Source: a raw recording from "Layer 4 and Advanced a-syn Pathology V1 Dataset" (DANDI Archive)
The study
Alpha-synuclein preformed fibrils, which seed Lewy-like aggregates, were injected into mouse primary visual cortex (V1), and neuronal calcium was imaged there in vivo months later. The collection covers layer 4 (Scnn1a-Cre:GCaMP8s mice) and an advanced stage of pathology (Thy1-jRGECO1a mice).

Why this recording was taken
It is one of many, from the advanced-stage set: live Thy1-jRGECO1a mouse 1218, 11 months after injection; the file does not say whether fibrils or control. The run is labelled DG, read as drifting gratings; stimulus times are not stored. Two-photon imaging of jRGECO1a, a red calcium indicator in excitatory neurons, brighter when they fire; it does not label aggregates. Left: fluorescence, fixed contrast. Right: same field, dF/F above each pixel's 30th percentile in this clip, 0% (black) to +77% (white); fine speckle is noise, embossed edges are tissue motion. The clip covers 0 to 59.6 s in 150 frames, from raw frames 372-971 of 1500 at 10 Hz, 4 averaged per frame (0.4 s), then aligned and smoothed, so fast events are blurred. Scale not recorded; bleaching not corrected; the view may be rotated or mirrored.

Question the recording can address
Which parts of the field, if any, change in fluorescence during the run, when, and do they change together or separately?

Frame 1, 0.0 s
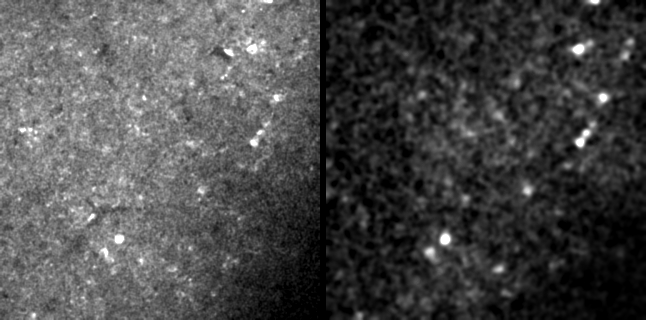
The field is a patch of primary visual cortex in a live mouse, where excitatory neurons carrying jRGECO1a sit in a felt of dendrites, axons and synapses. When such a neuron spikes, voltage-gated channels admit calcium, the indicator binds it and brightens, and the signal then falls by half in about 0.1 to 0.4 s in mouse V1 [PMC6181368, PMC4846379]; averaging and smoothing in this clip stretch even a brief event to about a second. In healthy V1, drifting gratings drive orientation-tuned subsets of cells. Alpha-synuclein pathology could alter that activity by damaging synapses or neurons, but this animal's treatment is unknown and aggregates are unlabelled, so the run can only show which structures are active and whether they act together.

A few compact structures stand well above their own baselines: a round, probable soma with a dimmer neighbour, several isolated spots, and a short row of three. The row's lowest member is rounded with a darker centre, as expected of a cell body whose nucleus excludes the indicator, so the row is more likely adjacent somata than one dendrite. The surrounding neuropil is also raised, by roughly 12% on average and most in the upper right. Many bright puncta in the fluorescence view have no dF/F counterpart; some may be indicator held in lysosomes, where jRGECO1a is known to accumulate [PMC4846379]. Whether the elevated spots are firing, or merely began brighter, depends on how they change next.

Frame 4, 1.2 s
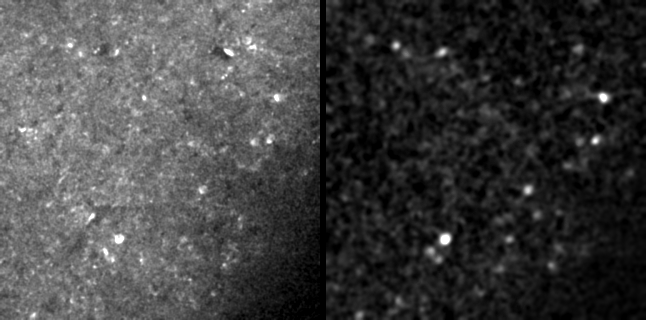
The active set turns over within about a second, and its members do not change together. Even the row of three fades in steps: the middle and upper bodies fall first, while the lowest still holds about three quarters of its signal at 0.8 s and is faint only by 1.6 s. That lag of about 0.4 s or more favours separate neighbouring cells over one process. The bright spot above the row and the neuropil decline over the same interval. Clearance of calcium after firing stops fits this pace, but the clip's smoothing would spread even an abrupt stop over roughly as long, so the rate alone says little. As these fall, other structures rise from about 0.8 s: one spot right beside the fading row, and several near the far upper edge of the field. The probable soma, the spot at the right margin and a mid-field spot stay high, so they may be firing steadily or simply sit at a brighter baseline.

Different neurons handing over activity would look like this. A slight shift in depth could too, but the fixed texture between the active bodies keeps its pattern, so there is no sign of one here.

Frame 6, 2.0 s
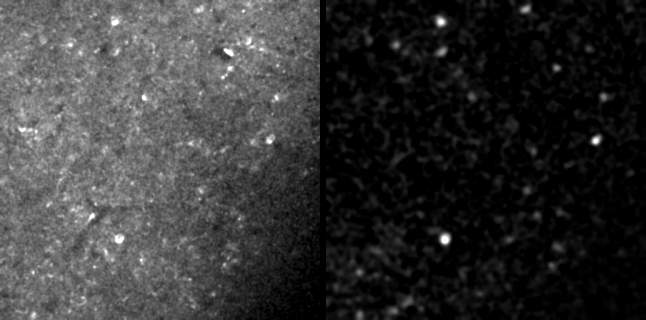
The active set keeps turning over, and the structures still change separately. The spot at the right margin and the mid-field spot, which had seemed steady, fall from 1.6 s and are much fainter by 2.0 s. Their earlier brightness was therefore a transient, probably a burst, rather than a lasting baseline. The probable soma stays bright while its dimmer neighbours fade, so they are not simply sharing its signal. A spot just below the right-margin one also persists, peaking at 1.6 s, while one near the upper edge rises over the two steps and another joins it.

The neuropil signal falls across the whole field, from about 8% to 3% in 0.8 s. That is too abrupt for bleaching and fits waning of synaptic input shared by many fine processes. The fixed texture and the dark gaps keep their pattern through both steps, so neurons taking turns to fire explains the turnover better than tissue moving in depth.

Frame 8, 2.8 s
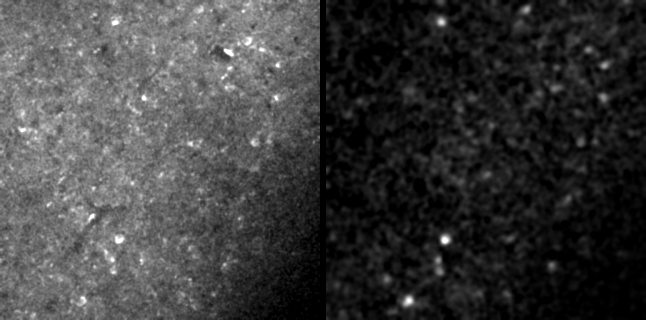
A new active site takes over toward the lower edge of the field as an older one shuts down. The spot below the right-margin one, which had persisted, dims by 2.4 s and is nearly gone by 2.8 s, as expected once firing stops. Over the same two steps a lower-edge body brightens strongly, and two small spots beside the probable soma rise later, by 2.8 s. They could be a process running past it or small neighbouring cells, but the soma itself shows no matching rise, so a shared source is unproven. The soma and one upper-edge spot remain elevated, while the latter's neighbour fades. The right-margin spot, which had just dimmed, begins to climb again.

The neuropil also rises faintly across much of the middle and upper field, from about 3% to 6%. Bleaching alone therefore cannot explain its ups and downs, and weak shared synaptic input is the likelier cause. Dark gaps and fixed texture do not change measurably with this step, so the turnover is better read as different neurons firing in turn than as a shift in depth.

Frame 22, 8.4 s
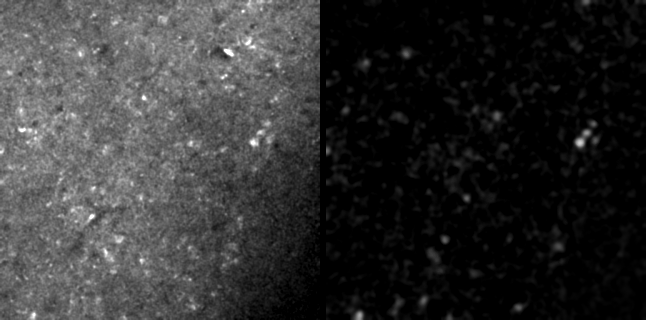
The probable soma loses most of its long elevation, but in steps. It stays bright through 5.6 s, falls to about 47% above baseline by 6.4 s, holds near 50% until 7.2 s, and is down to about 22% at 8.4 s, so its signal was a sustained transient, probably prolonged firing that slackened, not simply a bright baseline. Its ring shape stays in place throughout, so it has not left the focal plane. Other sites take shorter turns: right-margin spots at 3.2 to 3.6 s, one of them for a second time; one end of a broken upper-middle chain at 4.8 s; a body above the soma, peaking at 6.0 s; and two lower-field bodies between about 6 and 8 s.

From 7.2 s the lowest body of the right-side row flares, peaking at 7.6 to 8.0 s. Its two aligned neighbours rise with it more weakly and peak within one 0.4 s step, which suits neighbouring neurons with partly shared drive; the blur is too great to order them. The neuropil is also dimmest at 8.4 s, perhaps with less shared input.

The bright body beside the upper dark gap and the texture around it persist throughout, arguing against a depth change. Local calcium transients are therefore the likelier cause of this turnover.

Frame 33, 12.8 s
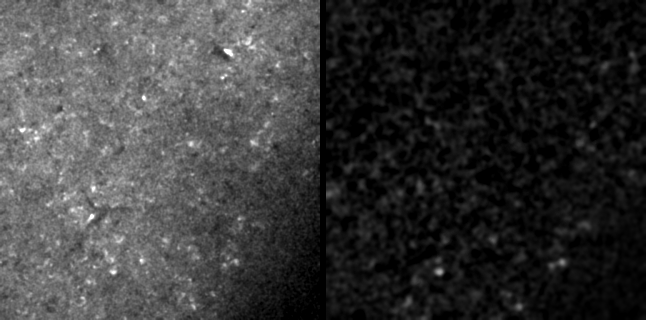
Individual sites keep switching on and off at their own times, and then the neuropil rises almost everywhere at once. The right-side row is largely quiet by 9.2 s. A mid-field body then brightens at 10.0 s, peaks near 10.4 s and is gone by 12.0 s. It sits on a punctum that stays in view before and after, so a calcium transient, probably a short burst of spikes, explains it better than a new structure drifting into focus. Lower down, the probable soma is not silent: it keeps a low signal from 8.4 s and lifts to about 35% at 11.2 to 11.6 s before fading. Its neighbour below joins around 10.4 s and outlasts it, so the two are probably separate sources.

By 12.8 s the neuropil signal lifts across nearly the whole field, from about 1% to 4% in one step, without a matching flare of the bodies. Shared synaptic input to many fine processes could do this; in other V1 recordings neuropil fluctuations are coherent over at least 200 µm [PMC5519560]. The branching dark gap at lower left, probably a vessel, keeps its contrast during the rise, so a depth shift is not needed to explain it.

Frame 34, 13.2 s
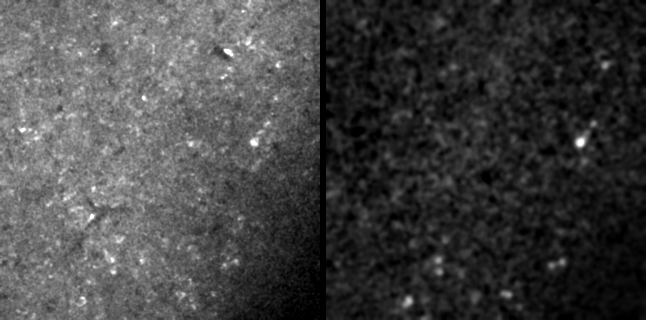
A right-side body switches on abruptly, going from barely above its baseline to the strongest signal in the field within one 0.4 s step. It is rounded, with its own outline in the fluorescence view, so it is probably a cell body, and a burst of spikes is the likeliest cause. Two smaller bodies in line with it, already visible in place, begin to rise in the same step, more weakly. They look like neighbouring cells rather than parts of one dendrite, so their near-common onset suggests shared drive, although the blur of the clip could hide differences of a few tenths of a second.

The neuropil keeps rising, to about 9% above baseline across all parts of the field, perhaps from broad synaptic input that also helped drive the burst; the stimulus timing is unknown. Toward the lower edge, some bodies fade as others nearby appear, while a pair at lower right holds steady. The tissue's fixed texture and the lower-left vessel-like gap do not change with this rise, so neither the neuropil signal nor the exchange at the lower edge looks like a depth shift.

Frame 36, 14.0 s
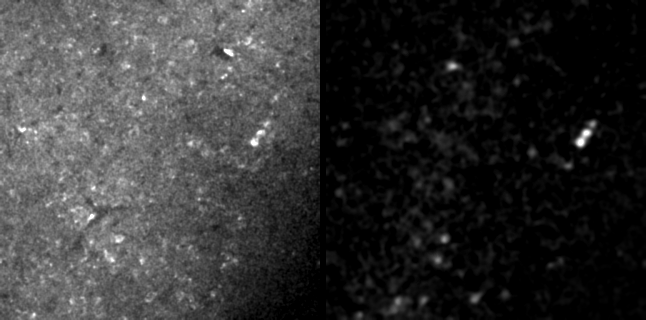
The right-side row stays active, but its members do not rise together. The lowest body is already strong at 13.2 s and stays bright; the middle one lags by about one 0.4 s step, reaching a comparable level at 13.6 to 14.0 s; the upper one had begun with the lowest, peaks at 13.6 s and stays weaker. Because the middle body rises last, nothing is spreading along the row from one end to the other. Together with the separate rounded outlines, this favours neighbouring neurons with overlapping but unequal drive over one dendrite.

An upper-middle body turns on by 13.6 s and holds, while the upper-right spot and lower-right pair fade. The neuropil rise collapses, from about 6% to 2% between 13.6 and 14.0 s, leaving weak patches in the middle and left. Shared synaptic input may have ended. The lower-left vessel-like gap keeps its lower limb and the fixed texture its pattern, so the fall does not look like a depth shift. The row's persistence shows that its signal does not simply follow the neuropil.

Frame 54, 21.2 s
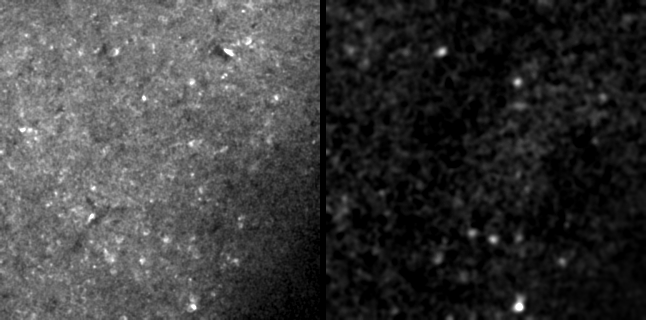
The right-side row dips and flares again, and its upper member then fires on its own. The lower and middle bodies dim together to about half or less of their peaks at 14.8 s and rebrighten together by 16.0 s, while the upper body barely follows and a new spot lights just below by 16.4 s. By 17.6 s only faint traces remain. The upper body then becomes the strongest of the three at 18.8 to 20.0 s, peaking near 55% with only weak signal below it, and another spot beside the row follows at 20.0 s; all are low by 21.2 s. Two members often share drive, but the third can act without them, as expected of separate neurons.

Elsewhere the probable soma recovers to nearly 50% around 14.8 s and fades by 17.2 s. A lower-edge body brightens from 16.8 s and stays high through 21.2 s, far longer than single-spike decay, so firing is probably sustained. A lower-field body peaks near 19.6 s, and two upper bodies join separately, by 20.0 and 21.2 s.

The neuropil is nearly silent at 15.2 s, rises in the centre-right by 18.8 s, then spreads more evenly. The vessel-like gap and fixed texture stay the same when it is high and when it is low, which favours shared synaptic input over a depth shift.

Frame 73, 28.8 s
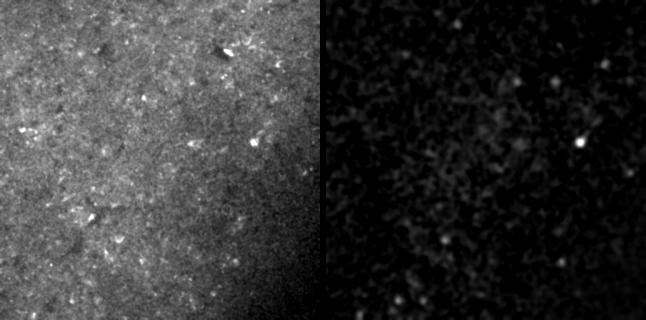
Activity moves from the lower field back to the right side, with sources overlapping but keeping their own timing. The lower-edge body, among the strongest at 21.2 s, does not just fade: it falls to about 39% by 22.8 s, recovers to nearly 70% at 24.4 s, dips, rises again to about 50% at 26.4 s, and is low by 28.0 s, as repeated bouts of firing would produce. The probable soma has a short bout near 22.8 s, and two mid-field bodies rise by 23.6 s and outlast single-spike decay. The lower-right pair rises twice, near 24.0 to 24.8 s and again near 26.8 s, with both members taking part each time. The spot active there at 22.4 s is a third, adjoining body. The pair's repeated agreement, more than chance timing would give, suggests two neurons with shared drive.

By 28.0 s a body at the upper right and the lowest body of the right-side row flare together after fainter starts at 27.6 s; the upper-right one fades first, and the row body is still bright at 28.8 s. The neuropil rises at 24.8 and 28.0 s but is low at 26.4 s, when the pair is strong, so those bodies do not simply mirror broad input. The fixed texture is unchanged, so refocusing is unlikely to explain these turns.

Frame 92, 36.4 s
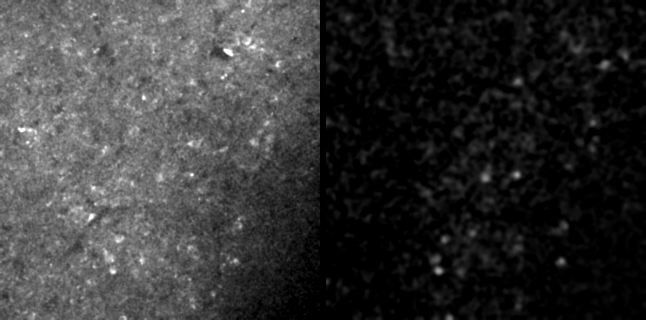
The probable soma, the same cell that held its signal at the start, becomes active again together with the lower-right pair. By 30.0 to 30.4 s all three are strong, joined by a mid-field body and the spot adjoining the pair, while the neuropil is almost silent and the right-side flare has gone. Shared drive to a few neurons could do this. The tissue's fixed texture does not change and the soma keeps its place, so a depth shift is unlikely. The pair dims by 31.2 s, but the soma lasts until about 32.0 s.

Activity then jumps to a different scattered set. Between 31.2 and 32.4 s two upper-field bodies, one above mid-field, the lowest body of the right-side row, a neighbour beside that row and the lower-edge body all rise, most peaking within about a second of each other. The neighbour outlasts the row body, still raised at 32.8 s, so those two are separate. Shorter turns follow in the lower mid-field (32.8 to 34.8 s) and near the upper dark gap (35.2 s). The pair's upper member rebrightens alone at 33.2 to 34.8 s, peaks at 35.2 s as its lower member rises, and the lower outlasts it at 36.4 s, so they share drive only partly.

At 35.2 s the neuropil rises mostly in a lower-middle patch, weaker by 36.4 s. This is probably local synaptic input, since uniform bleaching would not make a patch rise.

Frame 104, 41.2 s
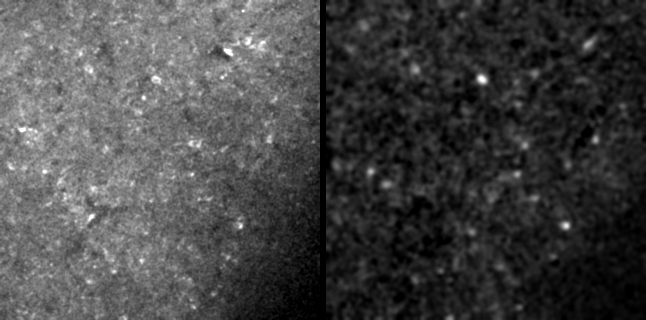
A neuron, or a process of one, just above the lower-left vessel-like gap goes through an active period of about two seconds, and activity then appears farther up the field. It begins rising by 37.2 s, peaks at 38.0 s, then fades by 39.6 s and is gone by 40.4 s. The same body had flared near 6.0 and 24.0 s and is faintly visible in between, so repeated bursts fit better than refocusing. An upper-middle body is faint at 38.8 s, peaks at 39.2 to 39.6 s and dims by 40.8 s, while neuropil stays low, so neither signal needs a field-wide rise.

The strong source at 41.2 s is a different, ring-shaped neighbour, probably a soma whose nucleus excludes the indicator. In that step neuropil rises almost everywhere, from about 4% to 10%, and several other bodies newly appear. The dark patch beside the right-side row is one of its members sitting below its usual brightness while the neuropil around it lifts, so it is not evidence of movement. The fixed texture still matches its earlier pattern to within its usual range, although it is starting to change. Shared synaptic input is therefore a good explanation of this step, with movement not excluded. The lower-right pair's upper member persists through most of this, dipping at 40.4 s.

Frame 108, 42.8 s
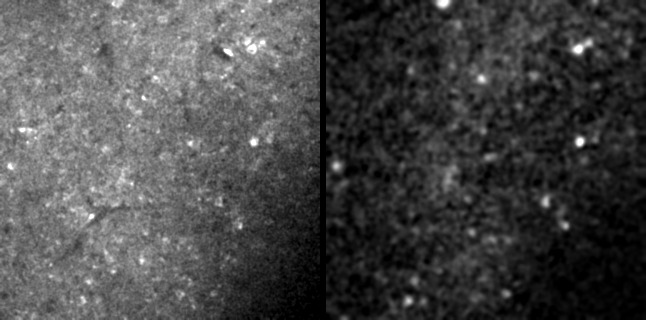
Several bodies take over at staggered times, and the tissue now begins to shift in depth as they do. From 41.6 s the fixed texture drifts away from the pattern it had kept for the first 41 s, so refocusing can add to any change here. Beside the upper dark gap, a faint streak lengthens by 41.6 s, then its lower end becomes a strong ring-shaped body by 42.0 s and holds. The same soma was bright at the start of the clip and again around 32 s, when the texture was steady, so renewed firing is at least as likely as its rising into focus. The ring-shaped source from 41.2 s stays bright through 42.4 s, then dims and shrinks to a spot by 42.8 s, as expected if its cell leaves the plane, though calcium clearance would contribute. The lowest body of the right-side row is only faint at 42.4 s and flares at 42.8 s, at the place it has always occupied.

Neuropil falls by 42.0 s and rises again at 42.8 s. The lower-left vessel-like gap keeps the same contrast, so it does not mark the movement, but with the texture changing, shared synaptic input cannot be separated from movement in this stretch.

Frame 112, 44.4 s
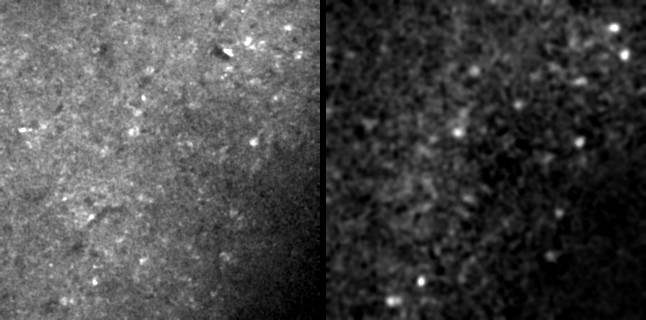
The active set is replaced almost completely within 1.6 s, probably with much of the exchange caused by the tissue shifting, since the fixed texture moves further from its earlier pattern. The ring-shaped soma beside the upper dark gap stays strong through 43.2 s and is gone by 44.4 s, at a pace calcium clearance could explain, but its ring also disappears from the fluorescence view. The top-edge and left-edge bodies and the lower-right pair fade too. Three lower mid-field bodies brighten together by 43.6 s and largely fade by 44.4 s; one is the probable soma that led earlier. Shared drive or a brief focal shift could produce this. Two upper-right spots, a mid-field body and two near the lower edge come on at staggered times.

The right-side row body holds in place and dims only modestly, making it the better candidate for sustained firing. From 43.6 s the neuropil becomes uneven: it stays raised on the left and in the upper right while the middle and lower right sink. Local synaptic input could raise some parts, but with the tissue moving, tilt or a changed depth may better explain the pattern.

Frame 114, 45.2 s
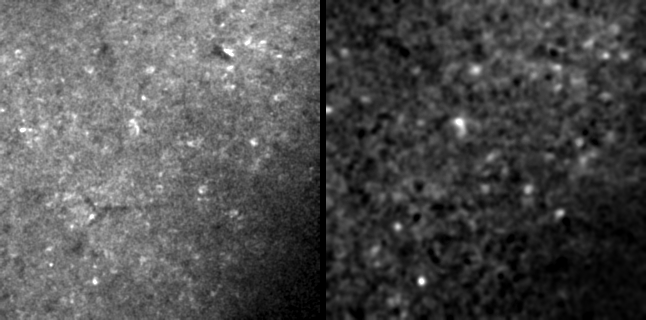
The neuropil reaches its strongest level so far while the tissue keeps shifting in depth, and a few sources keep their own timing. By 45.2 s the lower right and middle have recovered and the signal spans nearly the whole field, averaging about 14% and strongest in the upper right. The fixed texture departs furthest so far from its earlier pattern in the same step, and a ring-shaped probable soma newly visible right of mid-field fits a changed plane. The lower-left vessel-like gap looks much as before, so any shift is small. Movement and shared synaptic input, perhaps both linked to a change in the animal's state, cannot be separated here.

The mid-field body loses its compact lower spot by 44.8 s, then brightens as a hook just above. A different slice through one cell could do this, as could activity in an adjoining process.

The two upper-right spots decline over both steps, as expected if firing stops. The right-side row body holds through 44.8 s, then falls to about 42% by 45.2 s while still visible in place, so its firing may be slackening. One lower-edge body stays strong as its neighbour fades, so these two remain separable.

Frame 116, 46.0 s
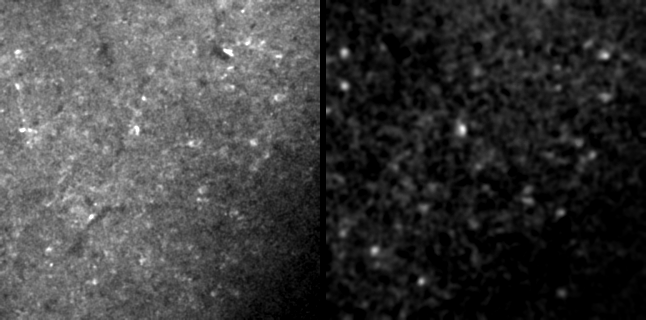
The broad neuropil signal collapses while the tissue is still away from its earlier plane. By 46.0 s that signal has sunk from about 14% to 6%, mostly in the last step and most completely in the lower right. The fixed texture is at its poorest match to the earlier pattern at 45.6 s and starts to return by 46.0 s, and fine processes emerge above the lower-left vessel-like gap and along the left margin. Movement therefore probably contributes, though the gap itself keeps its shape and waning synaptic input could account for much of the fall.

The mid-field hook loses its bright upper end while its lower part becomes a compact spot again, reversing the change at 44.8 s. That return favours different slices through one cell over activity passing to an adjoining process.

Two left-margin spots and one at lower left peak at 45.6 to 46.0 s as the neuropil falls, so they do not simply mirror it. The upper left-margin and lower-left spots sit on bodies already visible, making brief firing plausible, though refocusing could contribute. The lower-edge body dims in place, perhaps as its calcium clears.

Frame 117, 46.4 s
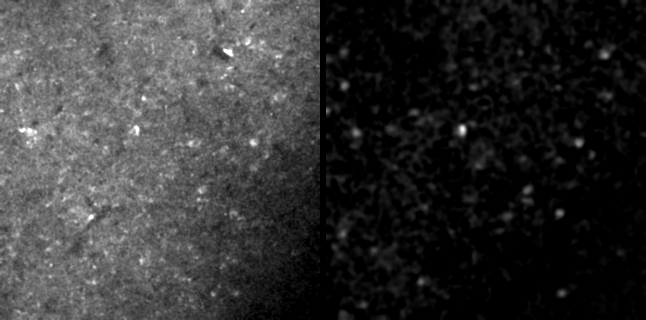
Neuropil signal sinks further, to about 2% overall, and unevenly: the lower right goes nearly silent while the rest keeps a faint grain. The lower-right shadow deepens in the fluorescence view in the same step, as it did from 43.6 s. The fixed texture is still changing from step to step, which favours tissue movement or tilt, although waning synaptic input could account for much of the fall.

The upper left-margin and lower-left spots drop steeply within 0.4 s, from about 50% to under 20%, and their bodies fade from the fluorescence view. I called brief firing plausible there, but passage through the focal plane now seems at least as likely, though fast calcium clearance could contribute. A neighbour within the left-margin cluster rises instead, as more of that cluster comes into view.

Two bodies resist the general fall. The compact mid-field spot stays fairly strong, and a right-side body, probably the lowest of the earlier row, brightens slightly while its neighbour dims. Because both were already visible in place, local calcium, probably from firing, remains plausible, but a single step cannot exclude refocusing.

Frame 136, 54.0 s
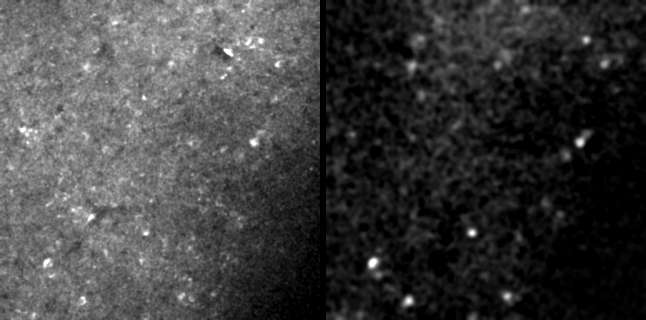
A few neurons stay strongly active while the broad neuropil signal all but disappears from the right half, so those bodies do not simply mirror shared input. The mid-field spot fades by 47.6 s and is gone from both views by 48.8 s, which either calcium clearance or loss of focus could explain. A lower-left body flares at 48.8 s.

Two adjoining right-side bodies then flare together by 50.0 s. They are the lowest and middle members of the earlier row, each with its own rounded outline. The lower one fades by 51.2 s while the upper stays strong to 51.6 s; both are weak at 52.8 s, and the lower dominates at 54.0 s. Partly shared drive to separate neurons fits best. The tissue's texture had been steady when this flare began, so refocusing is unlikely to have started it.

Another lower-left body rises at 51.6 s and stays strong from 52.4 to 54.0 s, probably through sustained firing, as does a lower mid-field body over the same period that had been active near 33.6 and 42.0 s. An upper-left body peaks at 52.8 s. Neuropil recovers from 51.6 s, forms a lower-middle patch by 52.0 s that lasts to 52.8 s, then rises mostly in the upper field by 54.0 s. The fixed texture shifts again between about 52 and 54 s, so local synaptic input and tilt or movement both remain possible there.

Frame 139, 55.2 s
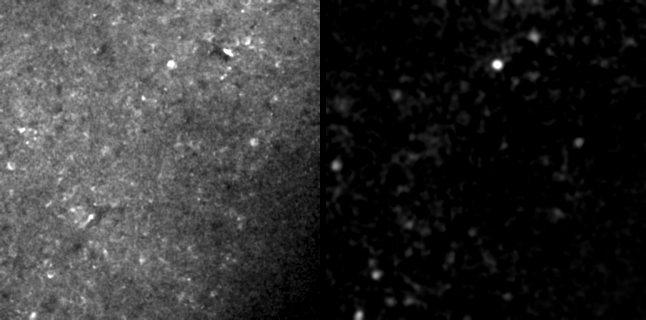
One upper-middle neuron, or a process of one, switches on as most other sources and the neuropil go quiet, so its activity is not a copy of broad input. Its body is faintly raised in place at 54.0 s, becomes strong by 54.4 s and holds through 55.2 s. The same site had flared around 39.2 s, before the tissue began to shift, which makes renewed firing likely, though refocusing could add to it.

The lowest right-side row body falls after 54.4 s and stays visible in place, as expected if firing stops and calcium clears. The lower-field bodies fall over the same period: the lower mid-field and lower-left ones lose about a third of their signal by 54.4 s and most of it by 54.8 s, and the lower-edge ones dim by 54.8 s. By 55.2 s most have largely left the fluorescence view, while left-margin and lower-left corner bodies appear. The fixed texture changes sharply from just before to just after 54.0 s, then settles, so a depth shift probably contributes to the start of this exchange, weakening my sustained-firing reading for the two bodies at 54.0 s. The neuropil sinks almost everywhere by 55.2 s, after the texture has settled, so waning synaptic input is likely to contribute too.

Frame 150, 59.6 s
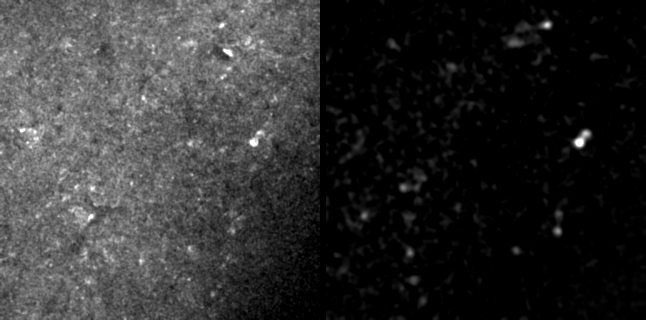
The field falls almost silent, then different sources come on in turn. The upper-middle neuron or process dims by 56.0 s and is nearly gone by 56.8 s, as expected once firing stops. By 57.6 s the neuropil rises, a lower mid-field body turns on strongly and stays high to 58.4 s, and a thin, beaded line, probably a dendrite or axon, appears at right. The fixed texture changes little over these steps, so calcium entering a process that crosses the plane explains the line better than refocusing. Its right-hand spot brightens alone by 58.0 s.

The lowest right-side row body, lost from dF/F by 56.0 s, returns at 58.8 s and is strong by 59.2 s; its upper neighbour follows and is bright at 59.6 s, just as the right-side neuropil collapses. This pair therefore does not copy broad input, and with the tissue steady, partly shared firing of neighbouring neurons is the likeliest cause.

Over the clip, compact sources mostly changed separately, with occasional pairs, and many came back at the same place; neuropil changed broadly. Without stimulus times, treatment or an aggregate label, none of this can be tied to gratings or pathology.

